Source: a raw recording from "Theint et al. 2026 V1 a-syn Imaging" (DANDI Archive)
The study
Lewy body dementias involve alpha-synuclein aggregates in cortical neurons and impaired visual perception. The authors inject primary visual cortex (V1) of Thy1-jRGECO1a mice with alpha-synuclein fibrils, which seed aggregates, or a control solution, then image the awake mice through a cranial window over the following months.

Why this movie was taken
It is one of many recordings of spontaneous or grating-evoked activity. Here, awake head-fixed mouse 271 faces a black screen 4 months after injection; the file does not say which injection it got. No stimulus events are listed. Upper layers of V1 are imaged at 10 Hz. jRGECO1a brightens when neurons and their processes fire; it does not report aggregates. Left: fluorescence. Right: rise above baseline (dF/F against each pixel's 30th percentile, smoothed, 0 to +83%); faint flickering grain is photon noise. The clip is a 59.6 s excerpt (raw frames 1748-2347 of 3000), 4 raw frames averaged per movie frame (0.4 s), so fast events are blurred. Frames are rigidly aligned; motion in depth remains and bleaching is uncorrected. Pixels are 1.1 µm; each panel is about 410 µm wide. The view may be rotated or mirrored.

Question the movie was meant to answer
Which cells or processes in this field change brightness without a patterned visual stimulus, when, and how often or together?

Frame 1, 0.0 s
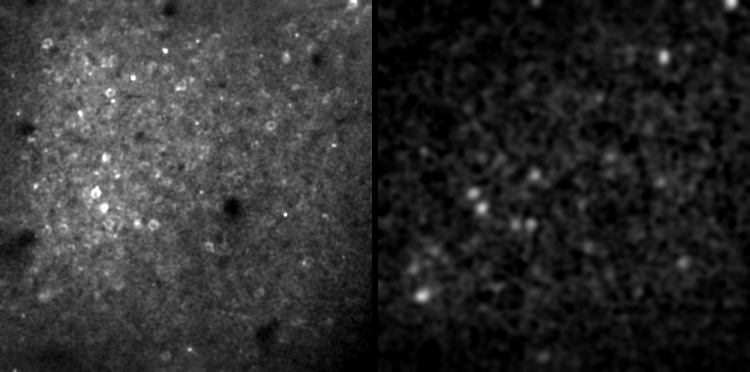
The tissue is a sheet of upper-layer V1 in an awake mouse, where Thy1-driven jRGECO1a labels mainly excitatory pyramidal neurons (PMC6181368). When such a neuron spikes, voltage-gated channels admit calcium, which binds the indicator and brightens it; extrusion and buffering then dim it. In four Thy1-jRGECO1a lines the signal halved within 110-180 ms after visual responses in anesthetized V1 (PMC6181368), so a cell that stops spiking can lose most of its rise within one 0.4 s frame. Many cell bodies appear as rings because the indicator largely stays out of the nucleus, and the hazy glow between them is neuropil, the mesh of dendrites and axons. The dark gaps are probably blood vessels, which lack indicator.

With only a black screen in view, firing should come mostly from recurrent cortical input and from arousal or movement, neither measured here. The recording asks which neurons fire, and how often together; in the wider study, whether seeded alpha-synuclein alters this. This mouse's injection is unknown, and aggregates are invisible.

Activity is sparse now. Fewer than a dozen soma-sized spots clearly exceed baseline, including two close pairs of neighbours and a strong isolated cell, while most neurons stay near baseline over a slightly raised neuropil glow. Several brilliant puncta show no rise. They are probably jRGECO1a accumulated in lysosomes, which stays fluorescent but responds poorly to calcium (PMC4846379), although labelled processes or autofluorescent deposits could look similar. One frame cannot tell whether the active cells started together or are already decaying.

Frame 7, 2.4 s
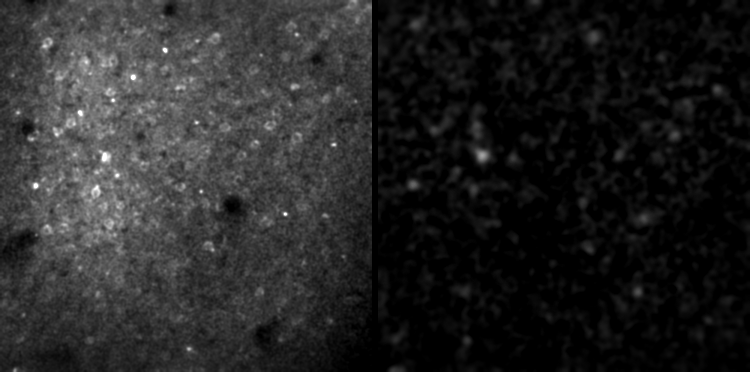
The neurons brighten in a staggered relay rather than as one synchronous burst, and the field then quiets. One close pair of somata stays bright through 0.4 s, joined by a third neighbour. By 0.8 s one member has mostly faded while the other persists, and a strong new cell appears farther away. Most of these signals are gone by 1.2 s, consistent with brief spiking followed by fast calcium clearance, probably from small, shifting groups of recurrently connected cells. The neuropil shows no matching surge that would suggest a strong shared input.

The cell that stands out now also rose modestly at 0.8 s, so it may be firing intermittently; the rest of the field is near baseline.

Some somatic rings sharpen as a cell becomes active and fade back into the glow as it falls silent, because the resting indicator is dim. The vessels, the other rings and the brilliant puncta keep their places and contrast, so the plane is steady enough to read these changes as firing.

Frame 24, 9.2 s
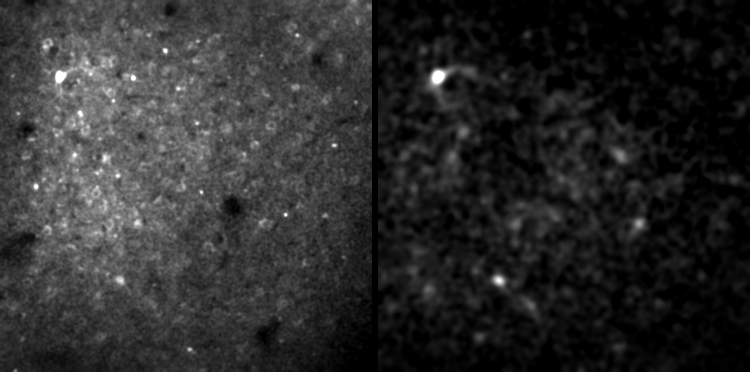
Activity in the field stays sparse and changes from cell to cell, with one strong early cluster, then rises more broadly by 9.2 s. At 2.8 s the neuron that stood out at 2.4 s reaches the top of the dF/F range together with two cells far from it, while neuropil lifts slightly. One of these stays saturated at 3.2 s as yet another soma strengthens, and all are near baseline by 3.6 s. Four widely spaced cells firing within 0.4 s of each other suggests loosely shared drive.

At 4.4 s one of two neighbouring somata in a previously quiet area fires, its neighbour joins at 4.8 s, and both are dim by 5.6 s, perhaps through shared input. The whole field then sinks, about 8% at 7.6 s and 13% at 8.0 s, almost equally everywhere, and recovers by 8.4 s. Puncta and rings keep their contrast through it, so a lull in neuropil calcium fits better than lost focus or less light.

By 9.2 s one soma, faintly raised at 8.8 s, is strikingly bright, with thin curved processes lit beside it, probably dendrites carrying calcium from back-propagating spikes. A second cell brightens next to a fainter elongated signal, and patches of neuropil rise modestly, suggesting wider synaptic drive.

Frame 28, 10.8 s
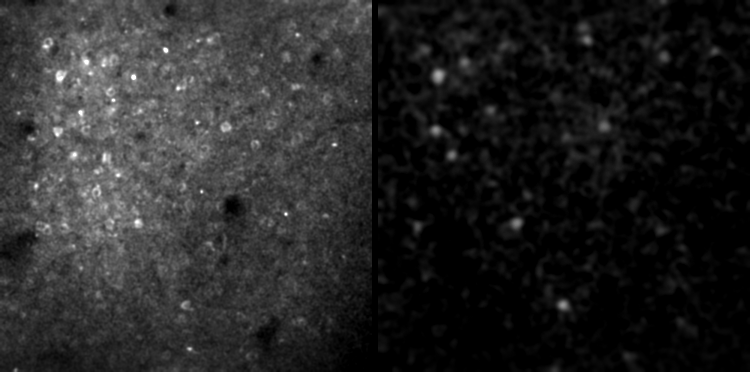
The wider activity at 9.2 s now plays out as a loose, overlapping sequence in a minority of neurons, then subsides. The strongest soma stays at the top of the range through 10.0 s and dims from 10.4 s, while its process fades earlier. A second neuron climbs from 9.6 s to a peak at 10.0 s, and its close neighbour peaks at 10.4 s. A more distant cell, already up at 9.6 s, stays bright at both times before dimming by 10.8 s. These gradual rises and falls at fixed positions fit spike-driven calcium entry followed by clearance.

The second cell of 9.2 s also fades stepwise, to a little over half its rise at 9.6 s and about a quarter at 10.0 s, although its elongated neighbour is gone sooner, as expected of a thin process that clears calcium fast. The neuropil stays about 5% up through 10.0 s and falls back by 10.4 s while some somata remain bright, perhaps because shared synaptic drive ended while those cells were still spiking.

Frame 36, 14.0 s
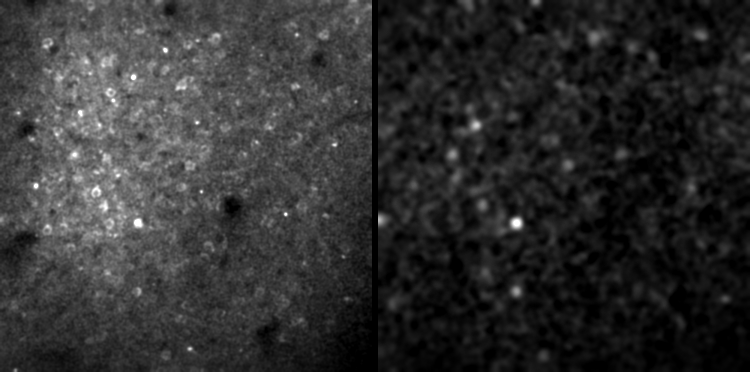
Two small groups of neurons fire in turn, separated by a field-wide dip. One soma, only modestly raised at 10.8 s, brightens through 11.2 s and stays bright at 12.0 s, when a cell far from it flares strongly. This second cell was modestly active at 10.8 s, so it probably fired again. At 12.4 s both are nearly back to baseline and the whole field drops about 10%, as at 8.0 s. The indicator clears fast enough for a fall within one frame, and puncta and rings hold their contrast, so a brief pause in neuropil and somatic activity is the simplest reading.

The field recovers by 12.8 s but few cells are active. At 13.6 s a different set lights up, including two cells far from the earlier ones, and these mostly dim by 14.0 s. The cell that had peaked at 10.0-10.4 s and gone quiet then rises from 13.6 s to become the brightest, with neuropil about 5% up. Activity thus keeps changing hands, with some neurons re-engaging within seconds, probably through recurrent input.

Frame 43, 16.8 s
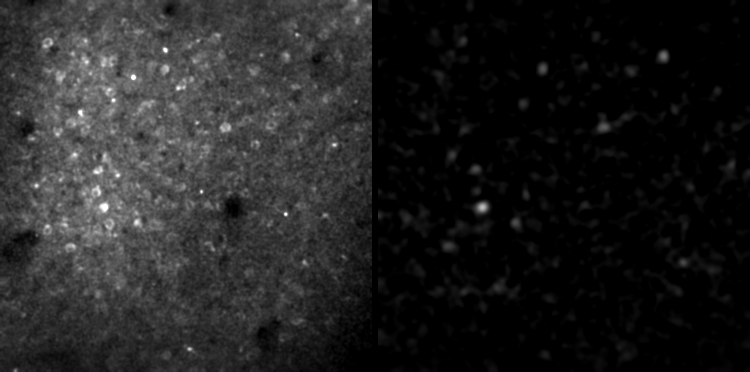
Firing passes through two successive, partly overlapping groups of neurons, and then the field dips. The soma that dominated at 14.0 s falls to a faint rise by 14.4 s, as expected when spiking stops and a fast indicator clears. A distant cell, which had also flared at 2.8 s, climbs from 14.0 s, holds near the top of the range at 14.4 and 14.8 s and fades through 15.2 s, while a cell at the field edge stays raised from 14.0 to 15.6 s; both probably spike repeatedly. At 14.8 s a loose group of neighbouring somata joins them, several lasting to 15.2 s. A different cell then holds a strong rise from 15.6 to 16.4 s, and another soma becomes the brightest at 16.4 s as two adjacent cells strengthen.

At 16.8 s most of the field sits about 5% low, a shallower dip than at 8.0 or 12.4 s. One soma, also active from 14.4 to 15.2 s, brightens against it while the 16.4 s leader falls silent. Rings and puncta remain in place, so the end of that activity is probably real: network drive falls while single cells can still fire.

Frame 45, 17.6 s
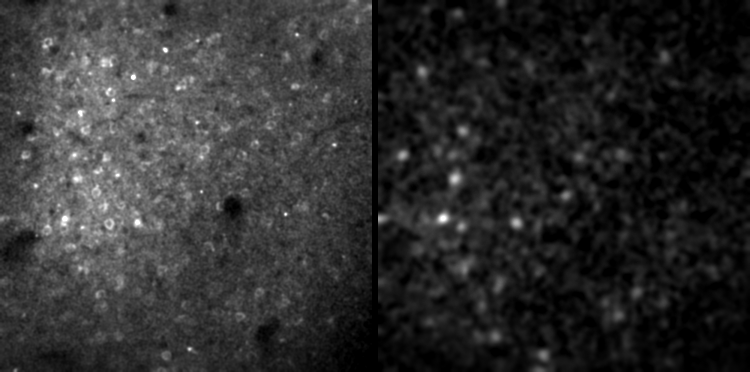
A new group of neurons becomes active as the field comes out of its dip. The soma that led at 16.8 s is only faintly raised at 17.2 and 17.6 s, compatible with calcium clearance after brief firing. The field is lowest at 17.2 s, about 7% down, so this dip lasts longer than the single-frame one at 12.4 s.

By 17.6 s about ten scattered somata stand out together. One, which had fired strongly at 10.0 and 14.0 s, kept a weak rise through the dip; most of the others were not distinct at 17.2 s, so they start within the same 0.4 s. The neuropil swings to about 5% above its usual level at the same time. This pairing of a lull with a broad rebound suggests a common drive that withdraws and returns, probably recurrent or arousal-linked. The steady puncta and rings argue against the tissue simply moving back into focus, although the 0.4 s frames cannot show which cell led.

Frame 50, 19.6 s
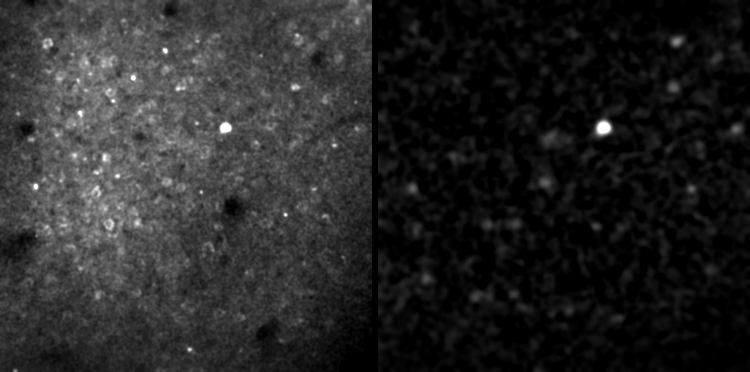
One neuron now fires far more strongly than its neighbours, probably in a sustained burst, while the group active at 17.6 s falls silent. The leading soma of that group fades by 18.0 s and nearly all its members are near baseline by 18.4 s, whereas the new leader, which had also been active at 11.2-12.0 s, is just emerging as a faint ring. It climbs through 18.8 s and reaches the top of the displayed dF/F range by 19.2 s, its dark nuclear centre lost in the glare. This stepwise rise at a fixed position fits calcium accumulating over repeated spikes.

At 19.2 s neuropil rises about 7% and many scattered somata flare in the same frame, two of them close to saturation, suggesting briefly shared drive, perhaps arousal-related. By 19.6 s that wider activity collapses, with one distant cell dimming to about half its rise, yet the strong neuron stays bright. One soma that flared at 19.2 s loses most of its rise while its ring stays visible, so it stopped firing rather than leaving the plane.

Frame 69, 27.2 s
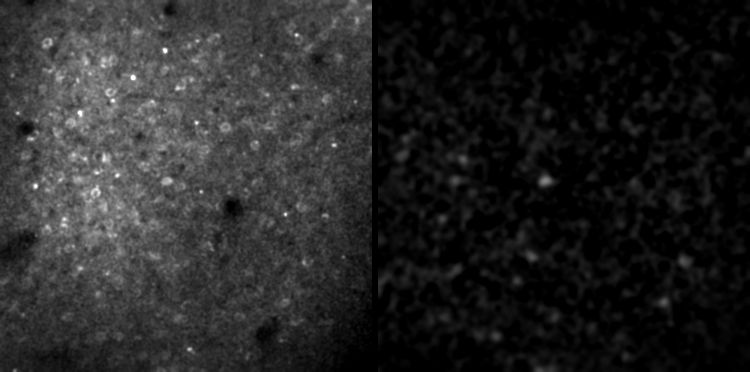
The neurons keep passing activity among small, changing sets, and the burst at 19.6 s ends without spreading to the field. That cell still holds about half its range at 20.0 s and has lost its rise by 20.4 s, as expected if spiking stopped and calcium was cleared. Its ring is still visible at 27.2 s with no rise, so it is in focus and quiet.

A short relay follows: one soma reaches the top of the range at 21.6 s, a near neighbour takes over at 22.0 s as the first fades, and a third, weaker cell rises at 21.6 s and again more strongly at 22.8 s. All are near baseline by 23.2 s. At 24.0 s neuropil rises about 4% with several scattered somata, then the field drops about 6% below its usual level at 24.4 s and stays quiet at 24.8 s before a milder recovery. Such rise-then-lull pairs suggest a shared drive that comes and goes.

Some neurons re-engage: one is raised at 23.2 and 26.0 s, and the brightest soma at 27.2 s was already weakly raised at 19.6 s. Strong responses thus remain isolated rather than network-wide.

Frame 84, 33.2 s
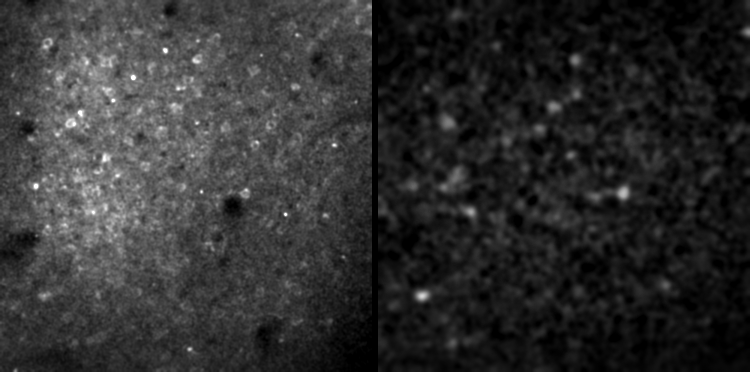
Firing keeps moving between small, changing sets of neurons, with two broader lifts that look like shared drive. The soma that led at 27.2 s is only weakly raised at 28.0 s, when two stronger cells and several weaker ones are active. At 28.8 s one soma flares near the top of the range, and at 29.2 s a neighbour that was already rising replaces it. The second cell's ring remains visible at 30.4 s with little rise, so calcium clearance explains the drop. A cell at the field edge rises weakly at 29.2 s, peaks at 30.4 s and then declines over the next second, a plausible sustained burst.

Two other cells flare at 30.8 s and persist into 31.2 s, when scattered somata and, slightly, the neuropil rise together, probably through recurrent or arousal-linked input. Most fade by 32.0 s, but one weakly active soma strengthens.

Neuropil lifts more clearly at 33.2 s, by about 5%, and a soma beside a vessel brightens as a sharp ring with an adjoining elongated signal, perhaps a dendrite. The isolated strong cell of 0.0 s is active again in the same frame.

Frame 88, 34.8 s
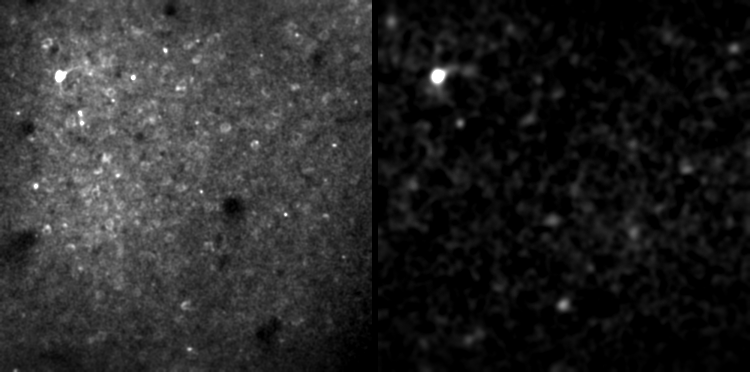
A single neuron now fires far more strongly than its neighbours, probably in a burst, as a brief relay elsewhere dies away. It is the same neuron that burst at 9.2-10.0 s. Its soma stands out by 34.4 s and reaches the top of the dF/F range by 34.8 s, and the same thin process lights beside it in both frames, probably a dendrite carrying calcium from back-propagating spikes. At 34.0 s its cell body is faintly visible in the same place without a rise, so it fires from rest rather than moving into view.

Before that, the soma beside the vessel stays bright through 33.6 s and fades at 34.0 s with its ring still visible, a clear firing bout. A second soma builds from 33.2 s to a peak at 34.0 s, when three distant cells are also bright. Most of these decline by 34.4 s, although one recovers slightly at 34.8 s. The neuropil is about 4% up when the burst starts and back to its usual level at its peak, so shared drive may have helped trigger the burst, which then continued locally.

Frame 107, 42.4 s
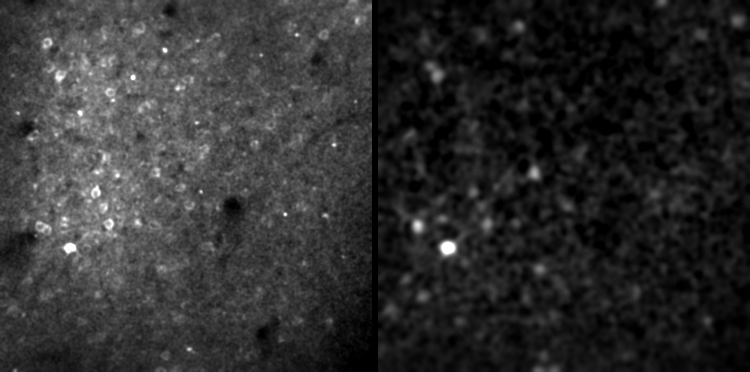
Single neurons keep dominating in turn, and several visibly re-engage. The soma bursting at 34.8 s has lost its rise by 36.0 s; at 42.4 s it is modestly raised again. One distant cell saturates at 36.4 s and another builds from 36.4 s to the top of the range at 37.2 s. Beside these, a neuron weakly raised at 36.0 s brightens at 37.2 s, is near baseline at 38.4 s and flares again from 39.6 to 40.4 s, probably firing two bouts. After a 7% field dip at 38.0 s a few cells in another area co-activate at 38.4 s; the strongest was already weakly up at 36.0 and 37.2 s.

At 40.0 s the repeating cell is joined by a near neighbour and a soma beside a vessel, with neuropil about 4% up, and at 40.4 s by another soma as the neighbour saturates. The whole field then falls 8-12% from 40.8 to 41.6 s, the longest deep dip so far. Rings and puncta keep their contrast while the diffuse glow drops, so reduced neuropil activity fits better than lost focus or less light.

By 42.4 s neuropil recovers to about 5% above its usual level, and the soma that led at 16.4 s, faintly up at 42.0 s, reaches the top of the range, probably bursting, with a less active cell nearby.

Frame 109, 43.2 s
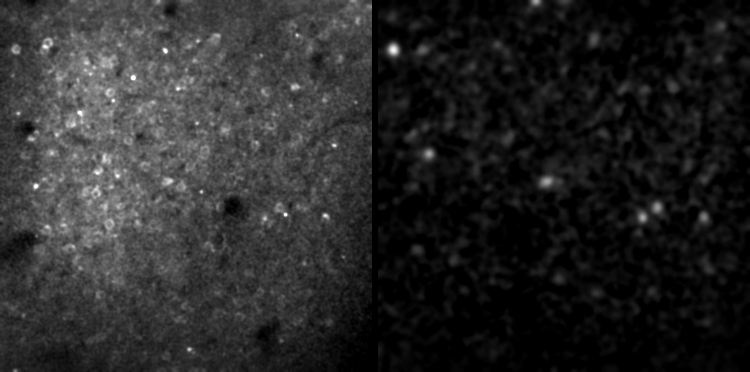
The burst at 42.4 s ends while a small, scattered set of other neurons takes over. The soma that topped the dF/F range falls to a moderate rise by 42.8 s and a trace by 43.2 s, with its ring still visible, and its less active neighbour declines more slowly. This stepwise fading fits spiking that has slowed and stopped, followed by calcium clearance.

Several new signals build rather than simply appear. A cell near the field edge, almost invisible at rest, is weakly raised at 42.8 s and becomes the brightest at 43.2 s as a sharp ring. Across the field, one member of a close pair is already active at 42.8 s and the second strengthens by 43.2 s, perhaps through shared local input.

Neuropil around the former burst falls back from its raised level, so the new activity is not a field-wide surge. Other rings there stay in place while only the active cells brighten, so the handover looks like a real change in which neurons fire.

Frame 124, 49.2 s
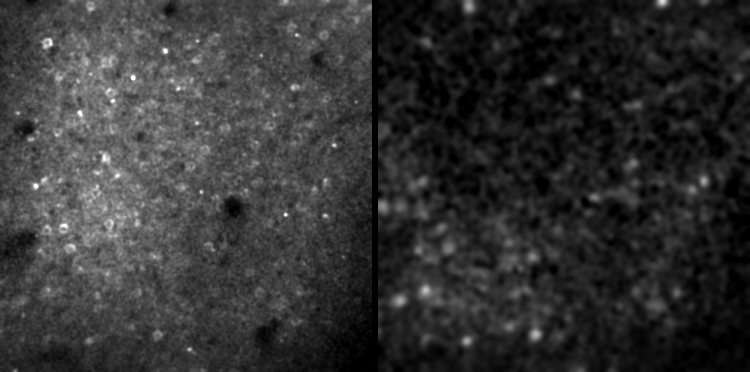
A local group of neurons fires in changing combinations between field-wide dips, and activity then returns as a rise in neuropil that starts on one side. At 43.6 s the whole field first lifts about 6% as one soma saturates. It decays through 44.4 s, while the edge cell of 43.2 s fades to its dim resting state. The same soma saturates again at 46.0-46.4 s, when a near neighbour joins it. By 47.2 s it is quiet while the neighbour reaches the top of the dF/F range and two cells nearby also brighten, plausibly through shared local input. Elsewhere another soma is active at 44.8 s.

At 45.2 and 48.0 s almost the whole field falls 9-10%, yet rings and puncta keep their contrast, including the ring of one cell active at 47.2 s. Reduced neuropil activity therefore fits better than defocus or less light.

From 48.8 s the neuropil on the side of the former group rises first, and by 49.2 s it is about 8-15% up there against 3-7% on the opposite side, with many somata weakly raised. The structure stays in place, so this looks like synaptic drive that begins regionally.

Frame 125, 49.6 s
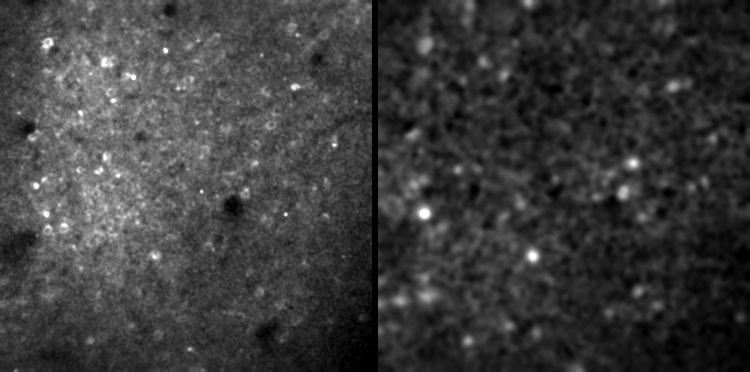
The neuropil rise of 49.2 s now spreads across the whole field and becomes the largest yet, with two widely separated spots at the top of the dF/F range. The diffuse glow is about 12% above its usual level, strongest on the side where it began and now 10% or more on the side that was quieter 0.4 s earlier. Dozens of somata rise weakly together, so this is the closest approach so far to a field-wide event, probably a broad synaptic drive linked to recurrent activity or arousal.

Both leaders were already modestly raised at 49.2 s, and one had been active with the 47.2 s group, so they build rather than appear from nowhere. The other is more compact than most active somata here and could be a small cell or a dendrite seen end-on. Near a vessel, two neighbouring somata strengthen together from weak rises, perhaps through shared local input.

The somata that led at 49.2 s mostly persist or weaken a little. Vessels, puncta and inactive rings keep their places, so the spread from one side to the other is better read as neural activity than as tissue tilting into view.

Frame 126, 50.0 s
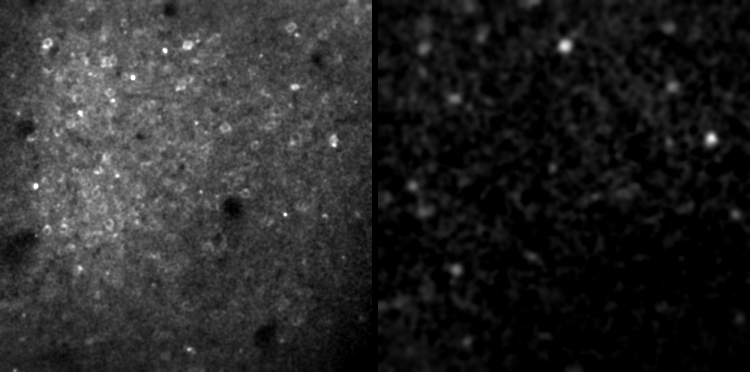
The field-wide rise at 49.6 s ends within 0.4 s, and two other widely separated neurons become the strongest. The two former leaders drop from near the top of the dF/F range to faint traces, back toward the dim state in which they are barely visible at rest; one still shows a brightened cell body. A fast indicator can lose this much in 0.4 s once spiking stops, and neighbouring rings and puncta stay put, so both had probably fired.

Both cells near the vessel also lose nearly all their rise while the ring of one remains visible, so they have probably stopped firing.

Neuropil returns to about its usual level rather than below it. It ends slightly low on the side where the rise began and 2-3% up on the opposite side, so the drive seems to leave the tissue in the order it arrived. Against this, one new leader, already modestly raised at 49.6 s, strengthens, while the other emerges from baseline, plausibly by spiking.

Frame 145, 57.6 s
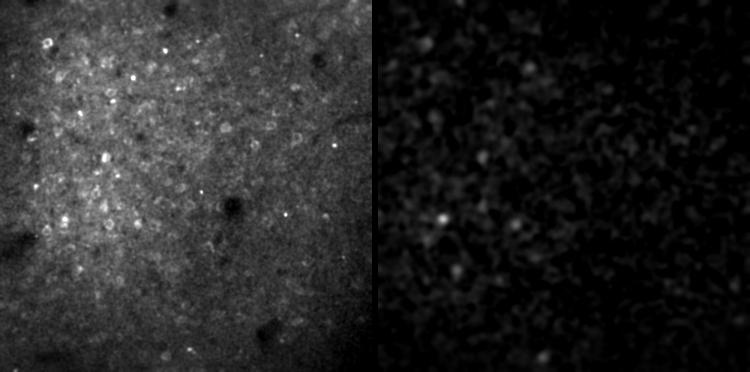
One neuron fires a strong, short burst, probably of repeated spikes, and activity then weakens and scatters, interrupted by deep lulls. A leader of 50.0 s stays bright through 50.8 s, when another soma saturates; that burst continues at 51.2 s as a second cell beside a vessel on the opposite side also flares. Both have lost their rise by 51.6 s. Their bodies stay visible, so calcium clearance explains the fall.

The field drops 4-8% from 51.6 to 52.4 s and about 11% at 53.2 s, with a brief recovery between, at 52.8 s, when two cells far apart flare strongly. One of these is the neuron that dominated at 10.0 and 14.0 s. Another soma stays raised at 52.4-54.0 s and saturates at 54.8 s before declining, suggesting sustained or repeated firing; it also led at 14.4-14.8 s. Scattered somata rise modestly at 54.8-55.6 s, perhaps through shared drive, then subside by 56.4 s.

The 10.0 s neuron fires again at 56.0 s and from 56.8 to 57.2 s. It has faded by 57.6 s, when a weakly active cell strengthens to a moderate rise. Strong firing thus remains sparse and mostly individual.

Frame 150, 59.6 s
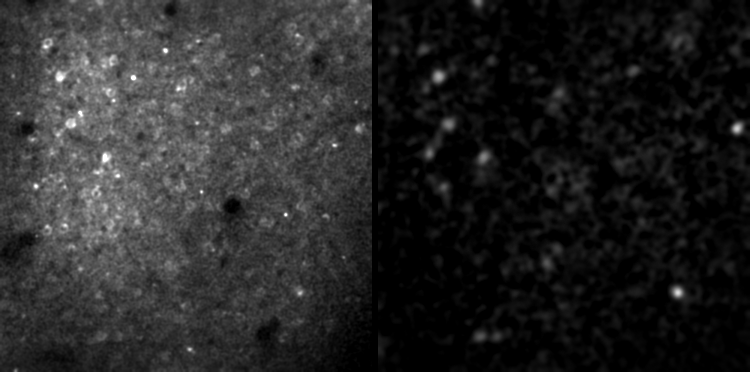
Activity keeps rotating among a few neurons to the end, some holding calcium for about a second and others flaring in only one frame. The leader at 57.6 s loses its rise by 58.0 s while the field stays near its usual level. A cell at the field edge, already weakly raised, strengthens then, weakens at 58.4 s, peaks at 58.8 s and nearly vanishes by 59.2 s, probably two bouts each followed by fast clearance.

Neuropil lifts about 4% at 58.4 s with two active cells in the same region, a plausible shared drive; one keeps a visible ring at 58.8 s without its rise, favouring calcium clearance. At 58.8 s the neuron that burst at 9.2 and 34.8 s fires a third strong bout, its process faintly lit again, and stays raised through 59.6 s, while two distant cells remain active from 59.2 s, suggesting sustained or repeated spiking. By 59.6 s several somata in this neuron's region join, including a persistently bright one weakly raised at 57.6 s, perhaps through local recurrent input. Across the clip, strong firing is sparse and mostly brief, with loose co-activation that peaked in the field-wide rise at 49.6 s.

